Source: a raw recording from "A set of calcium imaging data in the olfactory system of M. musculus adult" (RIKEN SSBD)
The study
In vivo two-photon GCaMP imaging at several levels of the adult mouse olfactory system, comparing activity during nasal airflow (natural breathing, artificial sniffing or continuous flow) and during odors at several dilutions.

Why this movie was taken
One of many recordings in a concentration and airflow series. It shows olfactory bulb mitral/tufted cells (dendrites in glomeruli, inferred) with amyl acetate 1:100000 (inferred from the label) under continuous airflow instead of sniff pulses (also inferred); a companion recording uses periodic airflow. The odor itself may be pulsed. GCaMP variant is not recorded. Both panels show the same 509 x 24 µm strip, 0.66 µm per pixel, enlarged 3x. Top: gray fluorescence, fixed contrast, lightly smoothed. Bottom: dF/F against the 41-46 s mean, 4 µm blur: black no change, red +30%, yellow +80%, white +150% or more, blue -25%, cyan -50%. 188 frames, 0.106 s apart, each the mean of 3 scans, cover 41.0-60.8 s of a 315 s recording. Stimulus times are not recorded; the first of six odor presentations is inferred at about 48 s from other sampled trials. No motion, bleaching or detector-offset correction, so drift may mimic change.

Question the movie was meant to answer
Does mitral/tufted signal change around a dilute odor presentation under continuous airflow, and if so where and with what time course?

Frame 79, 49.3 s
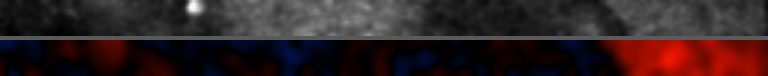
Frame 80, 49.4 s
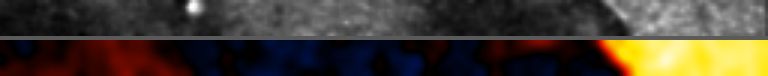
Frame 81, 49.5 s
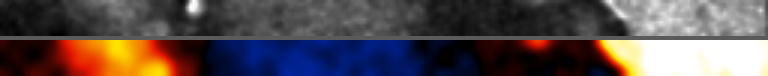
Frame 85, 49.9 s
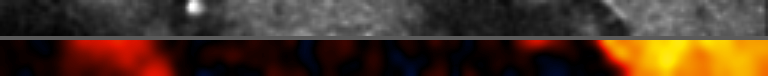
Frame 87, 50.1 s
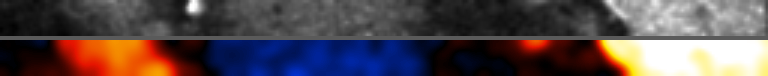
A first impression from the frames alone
Two paired bursts about 0.6-0.7 s apart under supposedly steady airflow. Frames: both glomeruli burst at 49.4-49.6 s and again at 50.0-50.2 s, the far end about 0.1 s ahead each time. No third burst of that size follows. Inference: without sniff pulses, the repeat needs another pacemaker, such as external tufted cells with feedback inhibition, uneven odor delivery, or leftover nasal airflow. The airflow-sensitive bright glomerulus shows no clear rhythm at this period before the odor, which weakens the airflow explanation. The spacing resembles the artificial sniff interval in the companion recording, so the bulb could be producing a sniff-like rhythm by itself.

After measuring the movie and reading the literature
Odor evokes two bursts without regular sniff pulses
In one odor presentation in one mouse recording labelled as steady nasal airflow, two odor-responsive areas brightened twice about 0.63 s apart while a third dimmed twice in step; what set this timing was not recorded, and odor arriving in two pulses is a more likely cause than a rhythm made by the brain.

What set the timing cannot be tested here: no odor, valve, pressure or breathing trace exists, and only 1 of 6 odor presentations, in 1 continuous-airflow movie, is available.

The double burst itself is real. In 2 of 2 named glomeruli the signal rises twice: far end +380% and +350% at 49.52 and 50.14 s, second glomerulus +250% and +190% at 49.58 and 50.21 s. The far end leads by about one frame. The first reader missed that the bright glomerulus dims 24% twice, in step, across its whole width. No other of 153 windows gave as strong a double event in any of the three, though the bright margin is small. Scan averaging, display scaling, motion and saturation do not explain it. Each interval is good to about 0.02-0.03 s.

That the bulb makes its own sniff-like rhythm is not established. Some evidence favours it. No sniff-period rhythm is detected outside the odor: 0.017 in the bright glomerulus against 0.327 in the periodic companion, although modulation below about 0.03 would be missed. The first burst also rises more gradually than in the companion and starts about 0.7 s later, as smoother odor arrival would. And the second glomerulus answers its second companion sniff far more weakly than the second burst here.

More evidence points to an external clock during the odor. The companion far end also gives two bursts, 0.61 s apart, and both responses last 1.17 s, close to two 0.60 s sniffs. Areas that brighten and one that dims share the interval within error. Far drive falls nearly to zero and restarts steeply. An odor delivered as two sniff-length pulses would do this (inference). So could chance: a single interval matches.

Leftover breathing lost support. A 0.9-1.0 Hz fluctuation I first measured did not survive autocorrelated surrogates (p = 0.14 and 0.35).

The nearest opened paper found no slow bulb rhythm under continuous deodorized flow in rats (PMC3027679); another cites its absence during continuous odor (PMC3432043). Mouse mitral/tufted signals follow fluctuating odor (PMC8127944). What is left as new is one unexplained in-step double response under a continuous-flow label.

I put two-pulse odor arrival at 62%, a bulb-generated rhythm at 15%, leftover flow modulation at 15%, on-off responses at 5% and anything else at 3%. The probable source, Iwata et al. 2017 (inferred), could not be opened; its Methods may settle it.

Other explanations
1. Bulb-generated rhythm (external tufted bursting or feedback inhibition released by smooth odor), about 15%. For: no detected airflow rhythm at this period; smoother first rise; the dimming could be lateral inhibition. Against: two near-full cycles then a stop; spacing and total duration equal to two sniffs; slow patterning reported absent under continuous flow or continuous odor in rats. Shared timing weakens independent glomerular pacemakers but not a bulb-wide rhythm.
2. Leftover breathing or flow unsteadiness unrelated to odor delivery, about 15%. For: some bright-glomerulus troughs are 0.53-0.74 s apart. Against: no significant rhythm outside the odor once autocorrelation is allowed for; the 0.9-1.0 Hz fluctuations that passed a simple shuffle do not survive it (p = 0.14 bright, 0.35 far). Bright and far are uncorrelated outside the odor (r = -0.05).
3. On and off responses to one odor pulse, about 5%. Against: same areas, sign and order, similar size in both bursts. Not tested with other pulse lengths.
4. Other, including imaging artefact, about 3%; motion, saturation and repeated frames were checked and found absent. Depth movement was not measured directly, but opposite-sign changes beside quiet gaps make it unlikely.

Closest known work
Nearest opened: PMC3027679 (passages), Courtiol et al. 2011, double-tracheotomized rats. Same: continuous nasal flow. Differs: deodorized air and LFP; no slow rhythm in 27 trials in three rats. Left as new: two in-step bursts to odor under a continuous-flow label in mouse glomeruli, cause unknown.
PMC3432043 (passages), Briffaud et al. 2012, rat intracellular: cites slow patterning absent during continuous odor stimulation; intrinsic conductances may shape slow oscillations. Differs: freely breathing.
PMC8127944 (passages): mouse mitral/tufted glomerular signals follow odor fluctuations. Supports pulsed odor as sufficient. Differs: awake, natural sniffing.
PMC6597857 (passages): artificial inhalation imaging; odor inhalation can suppress ongoing mitral fluorescence, as in the bright glomerulus. Differs: inhalation-driven.
PMC7378796 (passages): sniff-locked GCaMP signals. Differs: natural breathing.
PMC13330860 (passages): human bulb theta aligned to a single sniff. Differs: human, electrical.
PMC8059884 (passages): diverse glutamate input dynamics, including suppression. Differs: no continuous-flow comparison in passages read.

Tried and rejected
Hidden 1.67 Hz rhythm outside the odor: not detected in any of five regions by shuffle (p 0.27-0.87), nor in three regions with autocorrelated surrogates (p 0.11-0.37). The shuffle fit found it in 5 of 5 companion regions and the surrogate test in 3 of 3. An injected 0.03 was recovered, 0.02 was not. Simple mislabelling of a periodic recording is therefore rejected. My own 0.9-1.0 Hz rhythm was rejected by a check. Motion at 0.63 s, saturation and repeated frames: none. Small spot-position components near 1.14, 2.3 and 3.4 Hz were not pursued: sub-pixel and possibly aliased.

